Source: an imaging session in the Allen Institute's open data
# Over one hour of flashing pictures, many superficial inhibitory cells shift from the picture toward the pause

A mouse watches a picture flash on and off, and a group making up about a quarter of the inhibitory neurons in the upper part of its visual cortex slowly changes its timing. In the first ten minutes these cells, on average, rise when the picture appears and do little if it is left out. In the last ten they rise during the grey pause before the picture, turn downward soon after it arrives, and climb steadily if it fails to come. A larger and deeper group of inhibitory cells, recorded at the same moments, keeps its timing throughout.

Earlier work described these two patterns in one family of inhibitory cells in separate sessions, some with new pictures and one with pictures seen thousands of times. Here, with pictures that were presumably new, one set of cells moves from the first pattern toward the second within an hour. The session holds a second surprise. When the mouse gave up its task halfway through, nearly all the inhibitory cells became more active, and they went on reporting the pictures as accurately as before.

## The circuit and the experiment

Inhibitory neurons of the cortex come in several families. Parvalbumin (PV) cells restrain the cell bodies of excitatory neurons, and somatostatin (SST) cells restrain their dendrites. Cells containing vasoactive intestinal peptide (VIP) are concentrated in the upper layers and mainly inhibit SST cells, which inhibit them in return. The balance among these families helps decide how strongly the cortex answers its input.

In this adult female mouse, inhibitory neurons of all families made the calcium indicator jGCaMP8s. Two-photon imaging followed 809 of them in primary visual cortex, 9.5 times a second, at eight depths from 43 to 333 µm beneath one patch 400 µm wide. The label does not reveal a cell's family, so every family name attached to these cells below is an inference. Activity is given as ΔF/F, the percentage by which a cell's fluorescence exceeds its baseline. This signal lags behind firing and outlasts it.

For an hour, one of eight natural pictures appeared for 250 ms every 750 ms, with grey in between. The picture changed 296 times, and licking after a change earned water. On 185 occasions a flash was omitted. Five minutes of grey came before and after the task, followed by ten showings of a 30-second film. At this stage of the protocol, a new set of pictures replaces the set used in training. The mouse's history was not available, so their novelty is assumed. Licks were recorded, but no running, pupil or eye-position measurements were available.

## 1. A missing picture moves shallow and deep cells in opposite directions

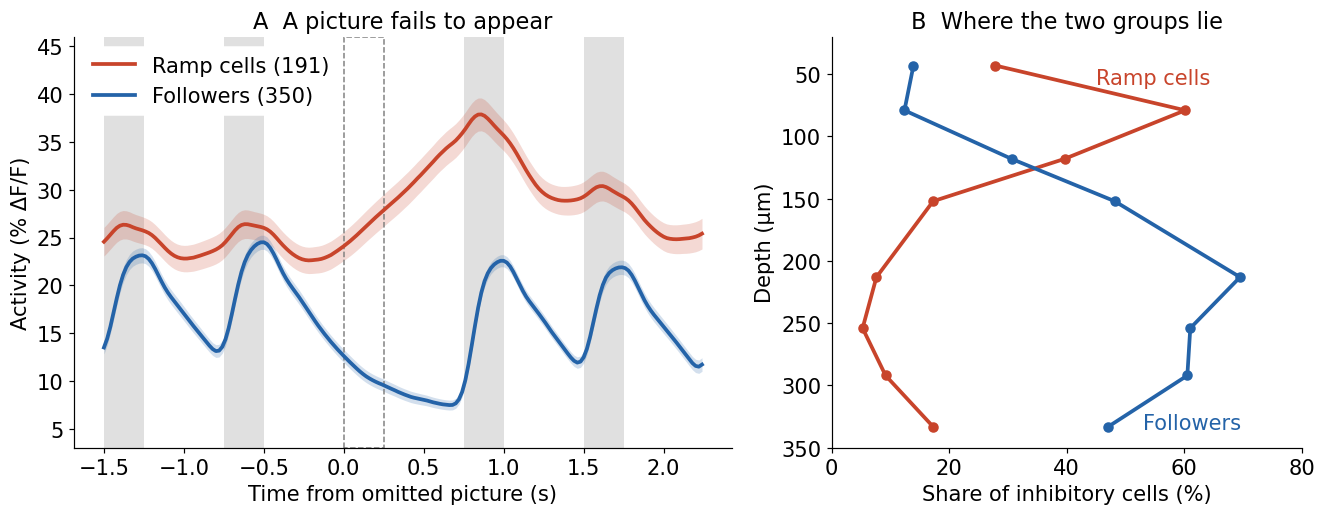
*Grey bars mark pictures and the dashed box marks the omitted one. In all figures, bands and error bars are standard errors.*

An ordinary flash made the population look uniform: averaged over the hour, it excited 723 of the 809 cells. An omission spread it out. In 191 cells (24%), called ramp cells here, activity climbed through the lengthened pause by an average of 9% ΔF/F. In 350 cells (43%), called followers, activity sank by about the same amount as the response to the last picture faded, and recovered with the next. The remaining third did neither reliably, and the two groups are the ends of a continuous range. Each cell's place in that range was consistent, with responses to alternate omissions correlating at 0.95 across cells.

Ramp cells made up 60% of the inhibitory cells at 79 µm and 40% at 118 µm, but only 5–9% between 213 and 292 µm. Followers showed the reverse, rising from 12% at 79 µm to 70% at 213 µm. The shallowest level, in layer 1, was mostly uncommitted, and ramp cells became somewhat commoner again at the deepest level (17%). Glow from surrounding fibres does not explain the difference, since 184 ramp cells and 338 followers kept their identity when that glow was fully discounted.

VIP cells are known to ramp during omissions in this task (Garrett et al., 2020, eLife), and they lie at about the right depth. The ramp cells are therefore probably rich in VIP cells, perhaps mixed with layer 1 types, since they are commonest near that layer's lower edge. The followers are probably PV and SST cells that lose their excitatory drive when the picture is absent.

## 2. Ramp cells shift from following the picture toward preceding it

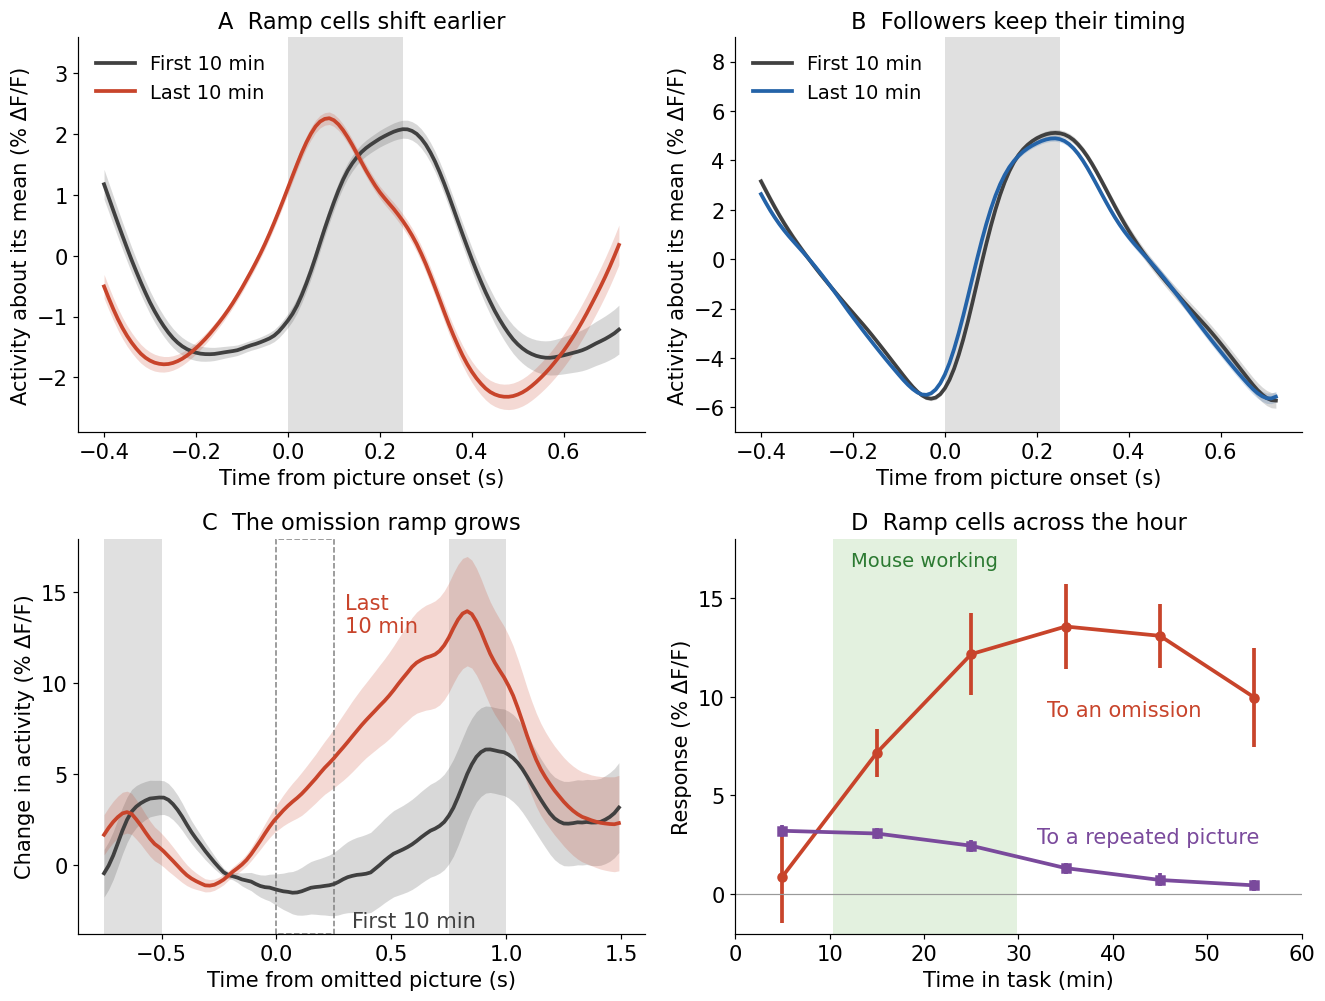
In the first ten minutes, the ramp cells as a group peaked 250 ms after picture onset, as the picture ended. In the last ten minutes they peaked at 90 ms, and their rise began about a quarter of a second before the picture appeared (panel A). The followers peaked at 240 ms in both periods (panel B). Individual cells moved less than the group's peak did: the median ramp cell advanced its whole cycle by 60 ms, and the median follower by 8 ms. About half of the ramp cells advanced reliably.

The net rise of ramp cells across a repeated picture shrank from 3.2% to 0.5% ΔF/F. It declined in 85% of them and for all eight pictures. Early on, the picture raised 125 ramp cells and lowered 15. By the end it raised 69 and lowered 49, so the conversion was well under way but incomplete. The followers' response stayed put, at 9.2% early and 9.1% late.

Several simple explanations fail, although changes in gaze or running could not be checked. The comparison uses only flashes free of licking, and the mouse was mostly ignoring the task in both periods. The focal plane drifted by no more than 1.5 µm. The surrounding fibres showed no new rise before the picture, and followers at similar shallow depths advanced by only 15 ms. The shift also began before the mouse quit and continued long afterwards.

The animal's state did matter. When the whole inhibitory population was active, the ramp cells' response fell from 3.5% early to 0.1% late. When it was quiet, the response fell only from 2.9% to 1.2%. In the most active moments, a rise before the picture was present even in the first ten minutes, at about half its final size; what came later was the downturn during the picture. In the middle of the session, the peak had already moved forward in active moments but not in quiet ones. Time seems to set how far the cells can shift, and state how much of the shift they show.

## 3. The omission ramp grows during the first half hour

The response to a missing picture grew as the response to a present one faded (panels C and D above). In the first ten minutes, ramp cells answered an omission with an average of only 0.9 ± 2.4% ΔF/F. They fell on most of those 31 omissions but rose by more than 10% on seven, so the ramp was at first an occasional event. The average reached 7.2% in the next ten minutes and 12.2% in the ten after that, then stayed between 10% and 14%. Across the entire population, 10 cells ramped detectably in the first ten minutes and 78 in the last ten, although the late period had fewer omissions. Cells identified only from the middle of the session showed the same contrast between its two ends.

The two changes seem to have run on different schedules, although the ramp's first step coincided with the mouse settling to work and may partly reflect that. The omission ramp was nearly full-grown while the mouse was still working. At that point the picture response retained three quarters of its size, and it kept shrinking to the end of the hour.

Garrett and colleagues found that VIP cells are driven by new pictures but are suppressed by familiar ones and ramp between them. They left open how quickly the change occurs. If the ramp cells are VIP cells, part of it can happen within roughly 500 to 600 flashes of each picture. One possible mechanism is that excitation by a new picture wears off and uncovers inhibition by the same picture. Another is that the inhibition grows, as SST responses do when a pattern becomes familiar over days (Hayden et al., 2021, Journal of Neuroscience). The followers' steady response shows neither a general loss of excitation nor a general growth of inhibition, so it does not decide between the two.

Familiarity itself remains an interpretation. Exposure, elapsed time and satiety all increased together, and no old pictures were shown for comparison.

## 4. The ramp looks more like release from inhibition than like a clock

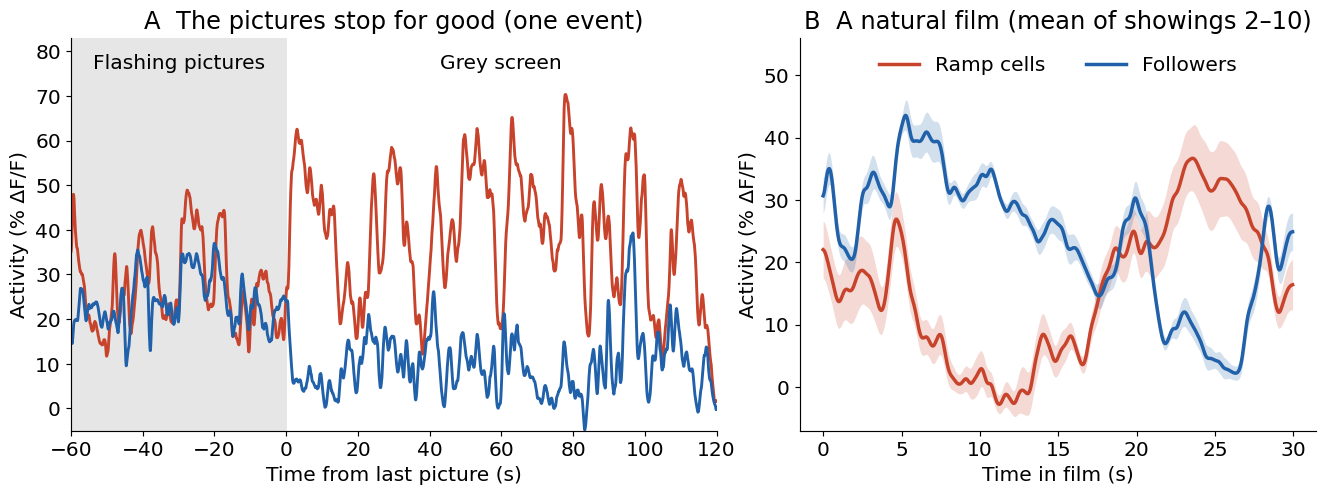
A cell that rises before a picture might be predicting its arrival, or might simply be recovering from the previous one. Three observations lean toward recovery.

First, the ramp passed smoothly through the moment when the omitted picture was due, with no peak there. It turned downward only about 90 ms after the next real picture appeared. This argues against a precise clock, though an expectation that keeps building would look the same.

Second, when the pictures stopped for good, the ramp cells kept going (panel A). They climbed from 20% to 63% ΔF/F in three seconds, far beyond the task's 750 ms rhythm, while the followers fell. This happened only once, and arousal may have contributed: the ramp cells made equally large jumps at 17 other moments, although the followers then always rose with them. The lasting change was smaller. Over the five minutes of grey, ramp cells swung widely around a mean of 35%, against 28% in the last ten minutes of pictures, while followers dropped from 23% to 8%.

Third, the same division appeared during the film, which has no flashes to predict. Compared with the preceding grey screen, the film lowered 85% of ramp cells and raised 82% of followers. The more a cell rose during omissions, the more the film lowered it (rank correlation −0.69), and this relation held at every depth. Within the film, the ramp cells were most active during a passage near the end in which the followers fell almost to baseline (panel B). That mirror image rests on only a few slow swings, so it is weaker evidence than the cell-by-cell relation.

Late in the session, the ramp cells thus behave as though continued visual input holds them down, although a changed picture still raised them by about 4% ΔF/F. Other work shows that VIP cells prefer weak contrast while SST cells prefer strong contrast, and attributes this to their mutual inhibition (Millman et al., 2020, eLife). A simple seesaw is not the whole account here, however. Omissions on which the followers fell further produced smaller ramps, not bigger ones. And from one showing of the film to the next, the two groups fluctuated together (correlation 0.65). The stimulus pushes them apart while something else moves them in common.

## 5. Inhibitory cells become more active when the mouse quits

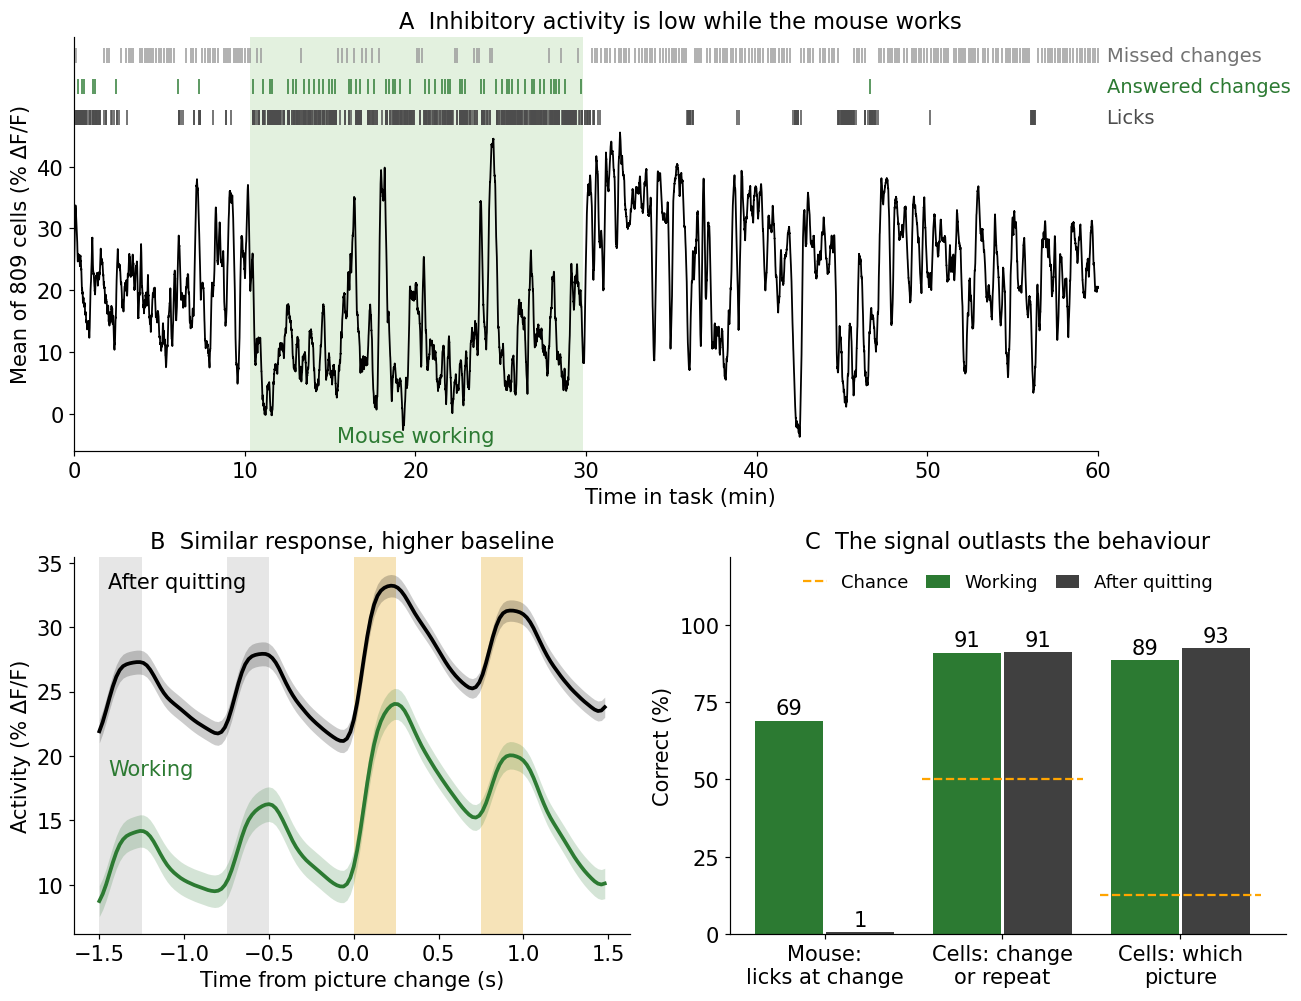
*In panel B, grey bars mark the old picture and amber bars the one that replaces it.*

The mouse started poorly, answering 8 of 54 changes in the first ten minutes. From about minute 10 to minute 30 it answered 56 of 81 (69%), while starting to lick at only 10% of repeated pictures. Then it stopped, and from minute 31 onward it answered 1 of 158.

Mean inhibitory activity, measured away from licks, was 20% ΔF/F during the poor start, fell to 15% during work and rose to 26% after quitting (panel A). That rise appeared in 93% of cells. Two thirds gained more than five percentage points, and only 1% lost that much. Ramp cells gained 15 points and followers 10. The rise was present at every depth and was weakest in layer 1.

Slow drift cannot account for this, because it was reversible. During brief returns to licking in the second half, activity dropped to 11%, against 26% in the rest of that half. Low activity was closely tied to spells of licking: more than five seconds from any lick, the contrast between work and quitting narrowed to 21% against 27%. A mechanical shift of the tissue would be expected to brighten some cells and dim others, whereas these moved almost all in one direction. The cells that gained most also tended to swing most with the population on the grey screen before the task (rank correlation 0.49). A similar state therefore seems to occur without the task.

The most likely cause is running, or the arousal that comes with it. Locomotion raises the activity of VIP, SST and PV cells together during visual stimulation (Pakan et al., 2016, eLife). This mouse may have sat still to work and run once it had drunk enough, but without wheel or pupil measurements that is a guess.

Whether high activity itself hinders detection is unresolved. During the working period, the mouse caught 20 of 26 changes that arrived when the cells were quietest and 16 of 26 when they were most active. That difference is within chance, and overall activity added no reliable prediction once recent behaviour was taken into account. Sorting by the ramp cells alone widened the gap to 23 of 27 against 15 of 27, which is a hint from few trials.

## 6. The cells keep reporting changes that the mouse ignores

A changed picture produced about twice the rise of the repeat just before it, 11.6% against 5.5% ΔF/F, and 527 cells showed this enhancement reliably. It belonged almost entirely to the first showing. The second and third showings evoked no larger a rise than an ordinary repeat, although calcium took several seconds to settle. The likely cause is rapid adaptation of the excitatory inputs tuned to the repeated picture, so that a different picture recruits fresh ones.

After the mouse quit, this signal rode on a higher baseline but lost little of its size, going from 12.4% to 10.9% (panel B above). The population's first 260 ms of activity, well before the typical lick at 580 ms, distinguished a change from a repeat on 91% of held-out flashes during work. It did so on 91% after quitting too (panel C). Within the working period, caught and missed changes evoked similar responses.

The cells also reported which picture was on the screen. Single cells were broadly tuned, and a typical follower gave at least half its best response to six of the eight pictures. Yet 655 cells had reliable preferences. Together the population identified the picture from one flash 89% of the time during work and 93% afterwards, where chance is 12.5%. Broad but consistent preferences are what one expects of cells that pool many excitatory neighbours with unequal weights.

The mouse's failure in the second half therefore did not come from a loss of visual information in this circuit. It probably arose where that information is turned into action.

## 7. A few highly active cells are suppressed by pictures

Only 29 cells (4%) were lowered by the flashes on average across the hour. This is probably an underestimate, because the surrounding fibres brighten with each flash, and fully discounting their glow raises the count to 77. The 29 were scattered through all eight depths, and only 11 were ramp cells.

They typically reached their low point 280 ms after picture onset. Fourteen then rebounded to a peak about 200 ms after the picture vanished. They were unusually active overall, with a median level of 36% ΔF/F against 16% for other cells. They also gained the most when the mouse quit, 28 points against 8, although their wide range of activity contributes to that difference.

Such cells appear to receive a steady, state-dependent drive that each picture briefly interrupts. In recordings matched to gene expression, the small Sncg family of inhibitory neurons is almost uniformly suppressed by visual stimuli and is more active during running (Bugeon et al., 2022, Nature). The resemblance makes that family a candidate, though some VIP cells would fit as well.

## What this session adds

In this one mouse, the deeper inhibitory cells gave a stable account of what was on the screen, whether or not the animal used it. A shared state raised and lowered nearly all the cells with little effect on that account. The clearest change with time belonged to a mostly superficial group, which moved part of its activity from the picture into the pause.

If those cells are VIP cells, they would at first loosen SST inhibition while a new picture is being seen, and later loosen it more while the cortex waits for the next one. That consequence for excitatory neurons is a hypothesis, since none were recorded. Showing a fresh set of pictures at the end of the hour would test the role of familiarity: it should pull the ramp cells back into step with the picture.

